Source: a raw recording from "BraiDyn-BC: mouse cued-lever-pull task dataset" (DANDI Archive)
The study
An open collection of wide-field cortical calcium imaging with behavioural measurements. Over 15 sessions, water-restricted, head-fixed mice learned to pull a lever with the right forelimb within 1 s of a tone and hold it for a water drop. Mice were also imaged at rest and, after training, under anaesthesia during sensory stimulation.

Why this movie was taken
It is one of many routine recordings, not chosen for what it shows; training day 4 of 15, awake male, 105 days old, VGluT1-Cre::Ai162 (GCaMP6s in excitatory neurons; population signal, not single cells). Dorsal cortex through the intact skull; olfactory bulbs top, visual cortex bottom, left hemisphere left. Left panel: blue-excited fluorescence, fixed contrast. Right: blue minus violet dF/F against each pixel's 25th percentile, -4.5% (black) to +13% (white); some blood-flow signal may remain on vessels. The clip is 59.4 s of a longer session, 9 raw frames averaged per frame (about 0.3 s). Spatial scale not recorded. Tones: 3.9, 19.5, 36.5 s (successful pulls), 9.9 s (missed), 28.3 s (pull too short). Water: 4.4, 19.8, 36.7 s. Pulling and licking also occur outside trials, e.g. pulls 41.2-43.6 and 46.1-50.0 s, licks 36.7-42.4 s.

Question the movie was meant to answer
How does activity across dorsal cortex relate in time and place to tones, pulls, licking, water and body movement early in training?

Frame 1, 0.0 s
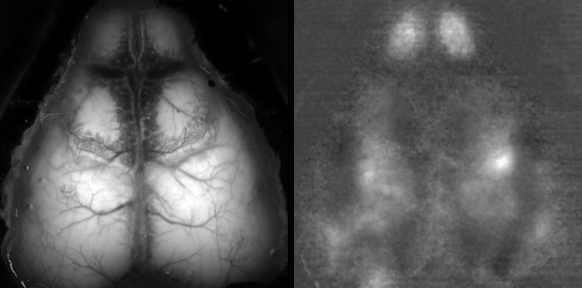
Excitatory neurons across the dorsal cortex and olfactory bulbs are reporting their pooled calcium here: spikes open calcium channels, GCaMP6s binds the calcium that enters, and fluorescence rises quickly but fades over roughly a second. Each pixel sums many cell bodies, dendrites and axons. Normally, auditory and frontal circuits help link a tone to an action, motor cortex helps drive the limb through descending pathways, and somatosensory cortex receives touch and limb feedback through the thalamus, mostly from the opposite side. The right forelimb should therefore engage the left hemisphere most directly, although movement and arousal often recruit both. The session asks how these signals are arranged around tone, pull, licking and water while the association is still being learned.

Before the first tone the mouse is already moving: the lever and lick sensors are both active at 0.0 s. The cortex is accordingly active but not globally excited. A compact group in the right hemisphere, probably in or near forelimb somatosensory cortex, is strongly active, with a weaker, broader counterpart on the left, while much of the medial and posterior cortex stays near baseline. The stronger right focus is on the wrong side for the pulling paw, so left-paw contact or licking posture is more likely than the pull alone. Both olfactory bulbs are also raised, plausibly through sniffing or odour input, independent of the task cue.

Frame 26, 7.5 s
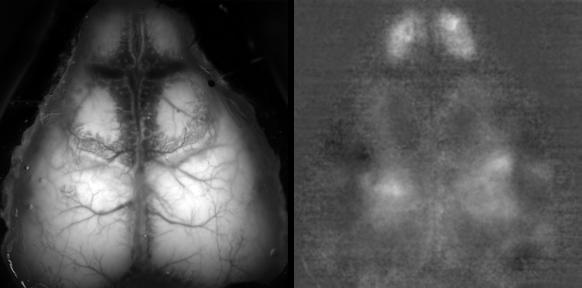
Cortical excitation follows the mouse's own movement. After early licking stops at 1.7 s the bilateral sensorimotor activity fades, and by 3.6 s it has nearly collapsed while the load sensor shows the mouse unusually still, so that quieting is not a response to the 3.9 s cue. Licking restarts at 4.2 s with a pull at 4.4 s, and by 5.1 s frontal, limb-related and posterior populations are raised together, consistent with licking, pulling, reward and arousal overlapping. Slow GCaMP6s prevents separating their contributions here.

The midline sinus and its branches brighten as soon as licking starts, before the water. Veins hold no excitatory neurons, and fluorescence excited by blue and by violet light both rise there, so the veins probably absorb less light because blood is briefly squeezed out of them as the body braces.

The olfactory bulbs drop well below baseline at 5.1 s but recover by 6.3 s. Blood-related change is small there, so altered sniffing at the start of the lick bout is plausible.

Paired sensorimotor foci remain through 7.5 s while the mouse still licks. The left focus is more medial and posterior than the right lateral one, so it probably includes hindlimb or trunk cortex, suggesting postural feedback rather than a purely forelimb response.

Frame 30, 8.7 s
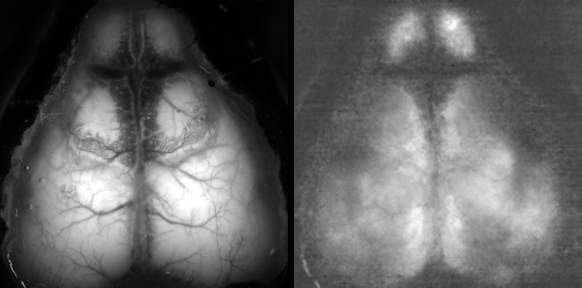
Excitatory activity shifts from local limb circuits to a bilateral, midline-weighted network as a long lick bout ends at 8.5 s, with no new tone or water. The right focus, probably forelimb somatosensory cortex, strengthens first, through 7.8-8.1 s, consistent with left-forelimb movement or contact. From 8.1-8.4 s, medial cortex rises in both hemispheres: posterior strips that are probably retrosplenial cortex, then more anterior medial strips, likely secondary motor and cingulate cortex, reaching about 11% and 8%. By 8.7 s a right lateral population, probably in posterior barrel cortex, has joined, while much of right visual cortex stays lower.

The near-simultaneous bilateral rise suggests shared drive from callosal, thalamic or neuromodulatory input, perhaps linked to stopping the licking or to a change of posture and arousal; limb activity coming first does not show that it caused the spread. Unlike at 5.1 s, the midline sinus stays darker than the flanking cortex, which favours a neuronal source. The olfactory bulbs dip to about 4% at 8.1 s and then rise alongside the cortex, so a common change in arousal or breathing could reach both.

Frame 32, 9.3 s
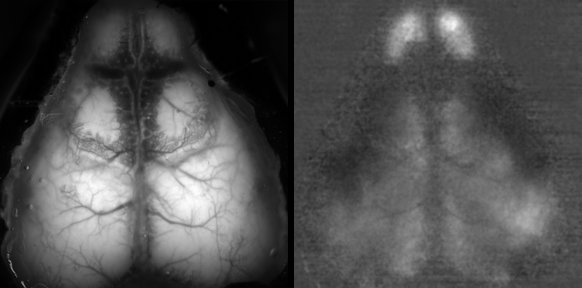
The bilateral burst ends almost as abruptly as it began, less than a second after licking stops. The medial populations, retrosplenial and frontal, fade together in both hemispheres by 9.3 s, as expected if a shared drive was withdrawn. GCaMP6s unbinds calcium slowly, so a fall this steep over 0.6 s suggests that firing dropped sharply near 8.7 s, and much of the remaining glow may be decaying indicator signal.

The decline is uneven. Lateral frontal cortex on both sides and left lateral sensorimotor cortex sink to or below baseline. The blood-sensitive violet signal is unchanged over lateral frontal cortex, so reduced firing is the likelier cause there, whereas it has fallen about 1% over medial and limb cortex, where darker vessels also fit mild vasodilation after activity. The right lateral population outlasts the right forelimb focus, so it probably has sustained local or sensory input. It lies opposite the whisker territory of the left hemisphere, so posterior barrel cortex is more likely than visual or auditory cortex, and whisker movement or contact could maintain it.

The olfactory bulbs peak at 9.0 s, half a second after the last lick, when the cortex is already falling, plausibly as sniffing resumes.

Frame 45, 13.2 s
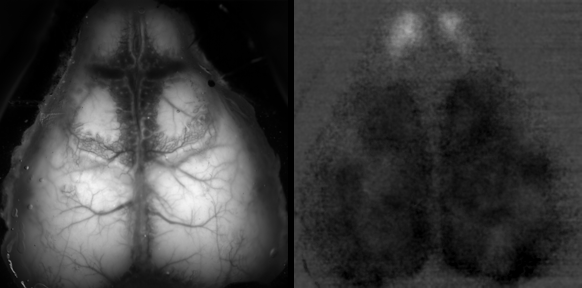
The missed tone is followed by a large bilateral cortical response, but the mouse also starts licking at 10.1 s, so the response cannot be assigned to the sound. Cortex is mostly below baseline at 9.9 s, with small right forelimb and probable barrel foci persisting. By 10.5 s both hemispheres have risen; by 11.4 s excitation concentrates in paired sensorimotor areas, probably limb and trunk, with weaker lateral frontal activity, near the tongue-jaw motor area mapped in other mice (PMC6859494). Unrewarded licking, with orienting or arousal, explains this without a pull. The sinus and its branches brighten at 10.2-10.5 s, as at the previous lick onset.

The bulbs lose signal as licking and cortex rise, then rebound by 12.0 s once licking has stopped at 11.4 s. The first trial showed the same dip with water, so swallowing is not needed; altered sniffing during licking is plausible.

The sensorimotor foci outlast the frontal signal, while posterior, probably visual, cortex falls first. By 13.2 s nearly all cortex is below baseline, with the mouse still. The blood-sensitive violet signal is near its usual level, so reduced firing explains this quiet better than vasodilation. The bulbs remain raised.

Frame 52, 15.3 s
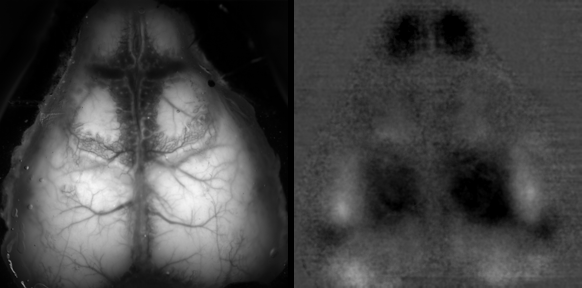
The cortex breaks out of its uniform quiet into opposed regional states while the mouse neither licks nor pulls and moves little. Paired lateral strips, probably barrel cortex, recover first, the left posterior focus standing out by 13.8 s, and both persist through 15.3 s. They lie where whisker input arrives in this cortex, so whisking or facial contact would plausibly drive them through the thalamus even when the body is still. Visual areas follow from about 14.4 s, strongest on the left at the end, while frontal cortex returns only to about baseline, with faint medial patches.

Meanwhile the medial limb and trunk territories sink further, especially on the right. These overlap the areas most active at 11.4 s, but delayed vasodilation does not explain the dip: the violet signal, which extra blood would darken, is about 2% above its usual level there. Lost limb and postural feedback during stillness is the better explanation, with subtraction of that raised blood signal making the dip look deeper.

The bulbs swing from raised at 13.5 s to well below baseline by 14.7 s, about 3 s after the last lick and without a broad cortical surge. A slowing or change of breathing is possible.

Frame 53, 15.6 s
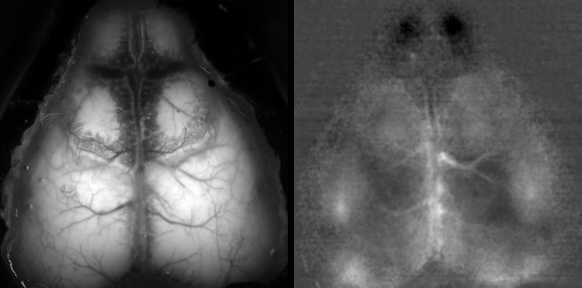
A new lick bout with a lever pull begins at 15.5 s, and a mixed neural and vascular change sweeps the dorsal cortex within 0.3 s, with no tone or water. The sagittal sinus and its tributary veins, especially a right-hemisphere branch, brighten most sharply. Veins contain no excitatory neurons, and blue-excited fluorescence there rises about 16% while the violet reference rises only about 6%, so subtraction leaves most of the change. Both rising points to less light-absorbing blood in the veins, probably as bracing for the movement raises pressure; the stabilised image shifts far too little for sideways brain motion to explain it.

Frontal and medial cortex also rise diffusely on both sides, which could include movement- or arousal-related firing. The depressed limb and trunk territories recover much of their loss but stay below their neighbours. Part of this is blood signal, because violet rises there too. The barrel and visual foci remain, suggesting that their local drive continues.

Similar venous signals appeared at 4.2 and 10.2 s. All three coincide with the start of licking, whether or not a tone came first. The bulbs partly recover as cortex rises, opposite to the earlier episodes, so the two are not rigidly opposed.

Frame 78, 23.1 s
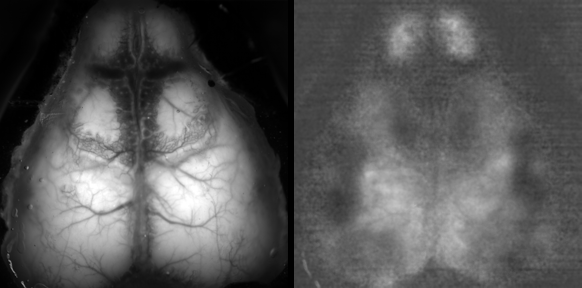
Limb and trunk circuits recover during an unrewarded lick bout (15.5-18.6 s), then join a broad bilateral response around the second successful trial. By 16.8 s the venous signal has largely gone while visual and limb foci remain, supporting separate vascular and neuronal components at 15.6 s. Visual activity fades by 18.0 s, leaving paired limb foci that weaken by 19.2 s after licking stops, so this activity precedes the 19.5 s tone and is better tied to licking.

The pull and licks restart at 19.7-19.8 s, and the sinus and right tributary flare strongly by 20.1 s, then fade. By 20.7 s lateral frontal, limb and posterior cortex are raised on both sides, consistent with movement, licking and arousal. Medial frontal patches and probable barrel cortex stay low, so recruitment is selective. A strong left limb focus appears at 21.9 s, about 2 s after reward while licking continues, too late for the initial pull command; paw release or licking posture is likelier. Activity then extends to probable retrosplenial cortex.

The bulbs are high before the tone, fall to baseline as licking begins and recover by 23.1 s. The cue-free dip at 14.7 s argues against a purely tone-driven cause.

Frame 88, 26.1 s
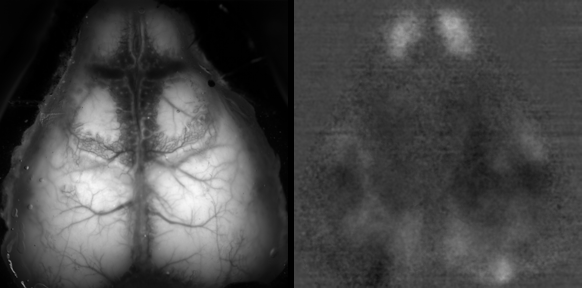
Limb and trunk circuits strengthen during a second pull at 23.6-24.4 s, late in the drinking bout, then switch off when pulling and licking both end. As probable retrosplenial activity recedes, the paired sensorimotor foci sharpen. The left becomes stronger and broader by 24.6 s, about 10% against 7% on the right, extending forward toward lateral frontal cortex. That asymmetry is the one expected of the right paw working the lever, while the right focus suggests posture or shared bilateral drive.

Limb activity falls steeply from 24.9 s, within a second of the last pull and lick. Retrosplenial strips then re-emerge by 25.5 s, suggesting a brief shift in network balance rather than uniform decay. By 26.1 s most cortex is below baseline, leaving weak posterior activity and a small right focus, probably visual. The right limb territory sinks deepest although the left had been more active, and blood signal has by then returned to its usual level, so delayed vasodilation does not explain the dip; loss of movement feedback is more likely.

The bulbs peak at 25.2-25.5 s as cortex quiets, about a second after licking stops, consistent with renewed sniffing.

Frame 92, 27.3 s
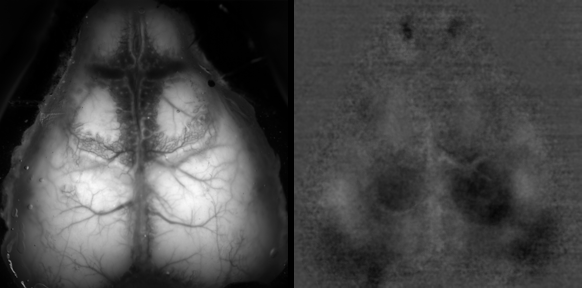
Limb and trunk circuits sink further during a still period while face-related cortex becomes active, repeating much of the 13.5-15.6 s sequence without a cue. The limb territories reach their lowest point at 27.0 s, deeper on the right, about 2.5 s after licking and pulling stopped. Extra blood is not the cause, because the violet signal is raised over the dips, not lowered. Reduced limb feedback fits better, since each dip is compact and excitatory populations just lateral to it are rising.

Those lateral populations shift backward, from anterior strips at 26.4 s, probably face and mouth cortex, to bilateral foci in probable barrel cortex by 27.0-27.3 s. Whisking or facial contact could drive them. The bulbs fall from raised to below baseline by 27.0 s, so a joint change in sniffing and whisking is plausible. Visual cortex falls this time, so its rise at 14.4 s was not an obligatory part of the pattern.

At 27.3 s the sinus and right tributary vein begin to brighten as the limb dips partly recover, just as a new lick bout starts at about 27.5 s. Some of that recovery is therefore probably blood signal.

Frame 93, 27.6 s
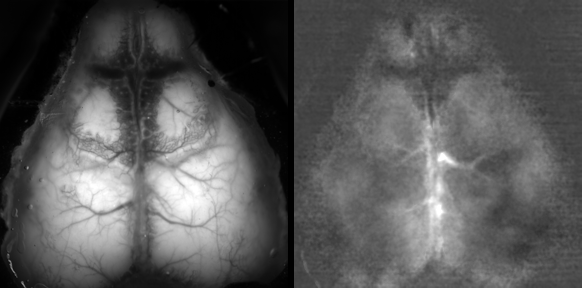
Licking begins at 27.5 s, 0.8 s before the next tone, and brings a rapid venous event on top of a broad rise across both hemispheres, so no cue triggered it. The sagittal sinus, its right tributary and several left branches brighten sharply within 0.3 s, much as at 15.6 s. Blue-excited fluorescence over the veins rises about 20% and violet about 6-8%, which favours less blood in the veins over a calcium signal. Sideways displacement of the brain is negligible, so pressure from bracing as the lick bout starts is the likelier cause.

The limb and trunk dips largely fill in. Violet rises there as well, so this recovery is partly blood signal. Diffuse gains beside the vessels, in frontal and probable retrosplenial cortex, could include arousal- or movement-related firing, while right posterolateral cortex stays low.

The bulbs appear to rebound, but part of that small gain is also shared blood signal. Limb quieting, probable barrel activity, a bulb dip and then a venous surge have now occurred in that order twice. The first three mark the still interval between lick bouts, and the surge marks the moment the next bout begins.

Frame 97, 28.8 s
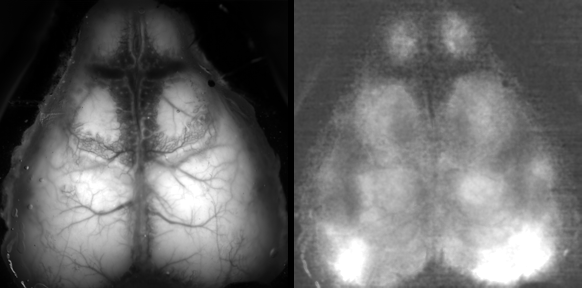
Excitatory neurons in visual cortex now fire strongly in both hemispheres, the most intense response so far, while limb and frontal circuits join around the 28.3 s tone and brief pull. Frontal and left limb activity was already climbing from 27.9 s, with the lick bout that started at 27.5 s. The posterior edges were also rising at 27.9 s, before the cue, then surged through 28.5 s and exceed the display limit by 28.8 s. Earlier tones evoked nothing comparable here, so sound alone is not enough. The active area covers the territory that light drives in this cortex, so visual input, eye opening or an arousal-related gain in visual responses could contribute. The venous signal has largely faded, favouring neuronal calcium.

The paired limb foci rise sharply by 28.5 s, consistent with pulling and postural feedback, but the right focus is at least as strong as the left, so simple right-paw control does not explain them. A small right lateral focus, in front of barrel cortex, also predates the tone. Its position matches tongue-jaw somatosensory cortex in other mice (PMC6859494), so contact during licking is a likelier drive than sound.

The bulbs are low at 27.9-28.2 s, then rise strongly.

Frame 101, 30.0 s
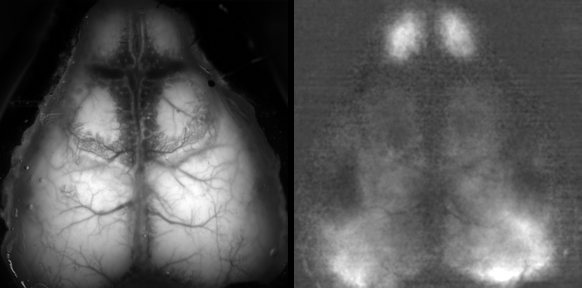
The visual response outlasts the limb and frontal activity, so it probably has its own sustained drive rather than simply following the brief pull. The right limb focus peaks at 28.8 s, as the pull ends, and declines from there. The left peaked slightly earlier and rises again briefly at 29.4 s, when frontal cortex is already fading and licking has just stopped, which suits right-paw release or postural feedback better than a pull command. By 30.0 s both have lost more than half their signal.

Visual cortex weakens unevenly. On the right, activity extends forward along its lateral side at 29.7 s, then leaves a bright lateral and posterior rim around a dimmer interior, so higher visual areas may be outlasting part of primary visual cortex. Blood follows the firing: the violet signal over right visual cortex falls about 5% by 29.4 s, as expected of local vasodilation. Because that signal is subtracted, the corrected response looks more sustained than the uncorrected fluorescence, which has dropped by nearly half by 29.4 s but is still raised at 30.0 s.

The right lateral focus gains a faint left partner at 29.1 s, consistent with mouth-related cortex on both sides during licking. The bulbs reach a strong peak at 30.0 s, about a second after the last lick, plausibly through sniffing.

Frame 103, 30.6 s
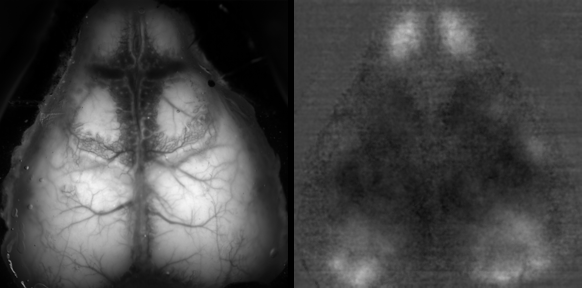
Excitatory activity outside visual cortex collapses into widespread quiet about 2 s after the too-short pull and just over a second after licking stopped at 29.2 s. Frontal, limb and retrosplenial territories sink together in both hemispheres, from near or above baseline at 30.0 s to below it by 30.6 s. The blood-sensitive violet signal is close to its usual level across these areas, so vasodilation is unlikely to explain the fall; loss of movement feedback and of a shared arousal drive, as the mouse goes still, is more plausible. The missed tone also ended in broad quiet, after a lick bout of only 1.3 s, whereas limb foci persisted after both rewards, when licking lasted over 4 s. The length of the lick bout accounts for this difference without a special effect of reward.

Visual cortex fades too but stays raised, the right keeping its rim and the left small posterior foci. Violet is still 2-3% low there, so vasodilation is local and the subtraction supports part of the remaining signal. A small right lateral focus, with a fainter left partner, remains in probable face-related cortex. The bulbs decline only modestly.

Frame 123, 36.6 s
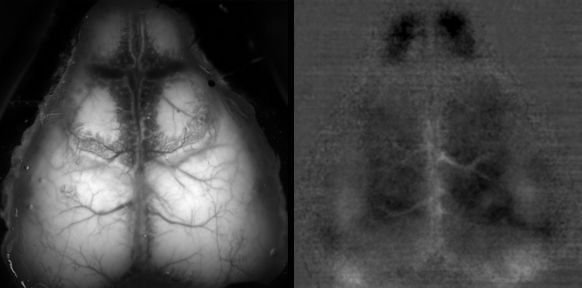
Limb and frontal circuits switch on with one unrewarded bout of pulling and licking, then fall silent until the next cue. The limb territories sink deeply by 31.5 s, especially on the right, and visual cortex loses most of its response. At 31.7-31.8 s the mouse pulls and licks again without a tone; the sinus and tributaries flare by 32.1 s, and by 32.7 s both limb foci and lateral frontal cortex are strongly active. The right limb focus is the stronger by 33.0 s, although the right paw holds the lever, so posture or the left limb contributes. This return without any water shows that reward is not needed.

Both signals fall once pulling and licking stop at 33.0 s, the frontal one slightly earlier, and the bulbs peak at 33.3-33.6 s. By 34.5 s most cortex is quiet. The limb dips are deep at 35.7 s, with the load sensor at its lowest. Violet signal is 2% above its usual level over them, so reduced firing is more likely than vasodilation. Lateral strips, probably barrel cortex, and posterior visual foci rise and the bulbs drop below baseline.

At 36.6 s the sinus and tributaries brighten again as the mouse pulls in response to the tone.

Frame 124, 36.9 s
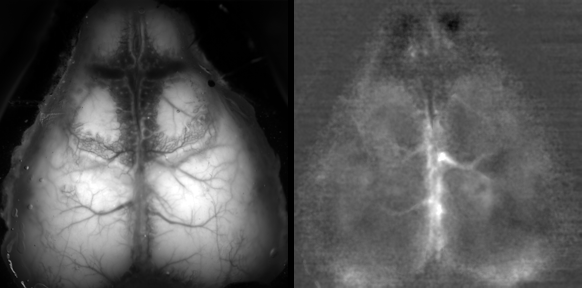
The venous signal surges as the mouse pulls and begins to drink, and limb circuits probably start firing beneath it. The sagittal sinus and its right tributary brighten far more than the tissue within 0.3 s, blue-excited fluorescence rising by about 20% and violet by about 7%. This again favours blood leaving the veins, plausibly from the effort of pulling or licking; the stabilised image barely shifts.

The right limb territory, among the deepest dips a moment ago, now holds a patch brighter than its surroundings. The blood-related violet signal there hardly changes between these two frames, and a shared offset would not reverse that local contrast, so excitatory firing probably contributes. It is ipsilateral to the pulling paw, which suggests posture or left-limb feedback. Lateral frontal cortex rises on both sides around lower medial patches, consistent with pulling, licking and arousal, inseparable here. Visual foci persist.

The bulbs partly recover, though they stay slightly below baseline and a small shared blood offset may explain part of that gain.

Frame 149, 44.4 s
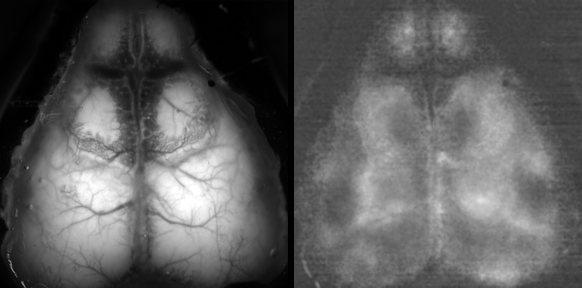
Limb circuits stay active through the drinking bout (36.7-42.4 s), and frontal activity follows licking more closely than the lever. By 38.1 s the venous surge has gone, leaving paired limb and frontal activity, which confirms neuronal recruitment beneath it. The limb foci persist through 40.8 s, before the unrewarded pulls begin at 41.2 s, so licking and its posture fit better than pulling. Visual cortex falls deeply by 40.8 s; blood signal is near its usual level there, so reduced firing is the likelier cause.

Lateral frontal cortex, which includes probable tongue-jaw motor cortex, strengthens by 42.0 s and fades after licking stops at 42.4 s, although pulling continues to 43.6 s. The bulbs then climb to a strong peak at 43.5-44.1 s, plausibly with renewed sniffing.

During this pause in licking, bilateral bands appear between somatosensory and visual cortex, probably posterior parietal and neighbouring higher visual areas, so they accompany or follow pulling more than licking. Licking restarts at 43.9 s. The sinus flares to one of its highest levels at 44.1 s, and by 44.4 s frontal activity is back, the bands remain, and the bulbs have collapsed from their peak. Probable barrel cortex stays low.

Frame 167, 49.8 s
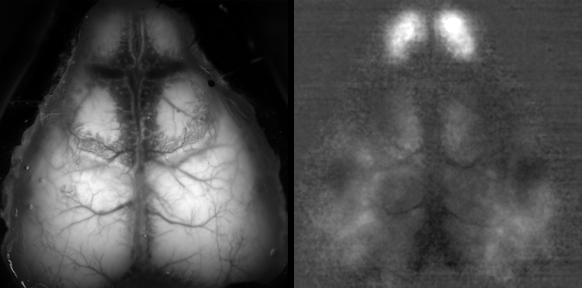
Limb and lateral frontal circuits run through the rest of the lick bout, which lasts to 48.0 s, then the active frontal population changes before cortex quiets. Paired limb foci are sharp at 45.3 s, ahead of the 46.1 s pull but well into licking, so licking and posture explain them better than feedback from that pull. They are nearly symmetrical at 46.2 s, again showing no simple right-paw bias. A left visual focus and right posterolateral activity flare at 47.1 s, while limb and lateral frontal cortex stay raised through 48.0 s.

Once licking stops, the medial frontal patches, probably secondary motor cortex and low until now, jump at 48.6-48.9 s in both hemispheres alongside posterior parietal bands. A medial burst also accompanied the end of licking near 8.5 s, so stopping or changing action is a possible trigger. By 49.8 s the patches are only weakly raised and limb cortex has fallen, although pulling is listed until 50.0 s, so cortical activity does not track the lever continuously. Vessels and the posterior midline darken and the violet signal drops about 2%, so increased blood volume accompanies this fall, with reduced firing.

The bulbs flare at 47.1-47.4 s and peak at 49.5 s, again after licking stops, plausibly with sniffing.

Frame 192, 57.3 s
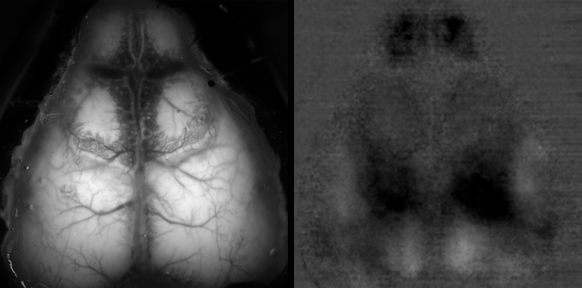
Cortex goes quiet, switches on with a short unrewarded lick bout, and goes quiet again. Pulling ends at 50.0 s and quiet spreads by 51.0 s, deepest over right limb cortex. By 52.2 s the limb territories remain low while lateral strips, probably barrel cortex, stand out and the bulbs are below baseline. At 52.5 s the mouse licks and pulls briefly, and the sinus and tributaries flare by about 12% within 0.3 s. Limb and lateral frontal circuits are then active on both sides by 53.4 s, the left limb focus strengthening around the second brief pull at 54.2 s, which suits the right paw.

That activity fades from 54.9 s after licking stops at 54.4 s, as the bulbs rebound to a peak at 55.2 s. Limb signal is deep by 56.1 s while the load sensor is at its lowest. Violet is slightly raised there, so reduced firing fits better than vasodilation. By 57.3 s the barrel strips and the bulb dip return, again suggesting coupled whisking and sniffing, and paired posteromedial foci stand out. They lie medial to the main light-driven territory, so retrosplenial or medial higher visual cortex is more likely than primary visual cortex. The interval between quiet states follows the spacing of lick bouts, so it reflects behaviour rather than a fixed rhythm.

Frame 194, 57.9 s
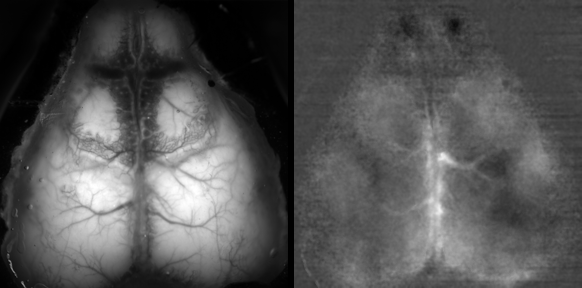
Licking and pulling start again at 57.6 s, without a tone or water, and the venous surge that has marked every lick onset since the first trial returns. The sagittal sinus, its right tributary and left branches brighten within 0.3 s, just after limb quieting, barrel activity and the bulb dip, so bracing that squeezes blood from the veins remains plausible.

By 57.9 s the veins have brightened further, and the limb and trunk dips fill while lateral frontal cortex rises on both sides around lower medial patches. The violet reference over limb cortex does not rise between these two frames, and the gain is larger in limb than in visual or barrel cortex. A shared vascular offset does not easily explain this, so excitatory firing is probably returning, although the limb territories are not yet active foci. The barrel and posteromedial foci blend into the rising cortex, suggesting that their selective drive is waning.

The bulbs read slightly higher but remain below baseline. With a little blood signal added there, this does not show that their dip has ended.

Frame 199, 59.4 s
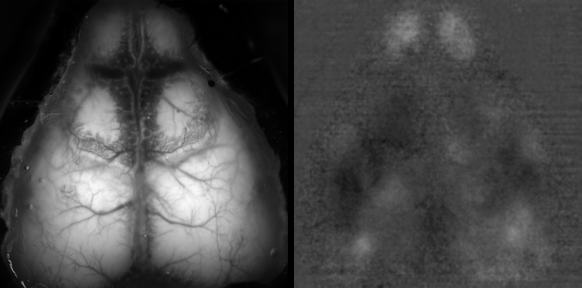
Limb and trunk circuits fire in a brief bilateral burst during the short pull and lick bout of 57.6-58.5 s, confirming that excitatory firing was returning beneath the venous signal. Paired foci emerge by 58.2 s while the sinus is still bright, then stand out at 58.5 s once it has abruptly cleared, just as licking and pulling end. Losing that signal within 0.3 s suits release of a pressure change better than slow venous drainage. The near-symmetry suggests posture or whole-body movement rather than the right paw alone, although that paw is working the lever.

By 59.4 s limb and frontal signals have collapsed, about a second after the movement stops, while small bilateral posterior foci, probably visual, persist with their own drive. Sinus and veins darken from 58.8 s and the violet signal falls about 2% over posterior cortex and midline, so rising blood volume accompanies the early fall, alongside reduced firing.

The bulbs plunge to the display floor at 58.5 s and are raised by 59.1 s as licking ends, plausibly through altered sniffing. Violet also drops about 3% there at 58.5 s, so blood contributes to how deep that dip looks.

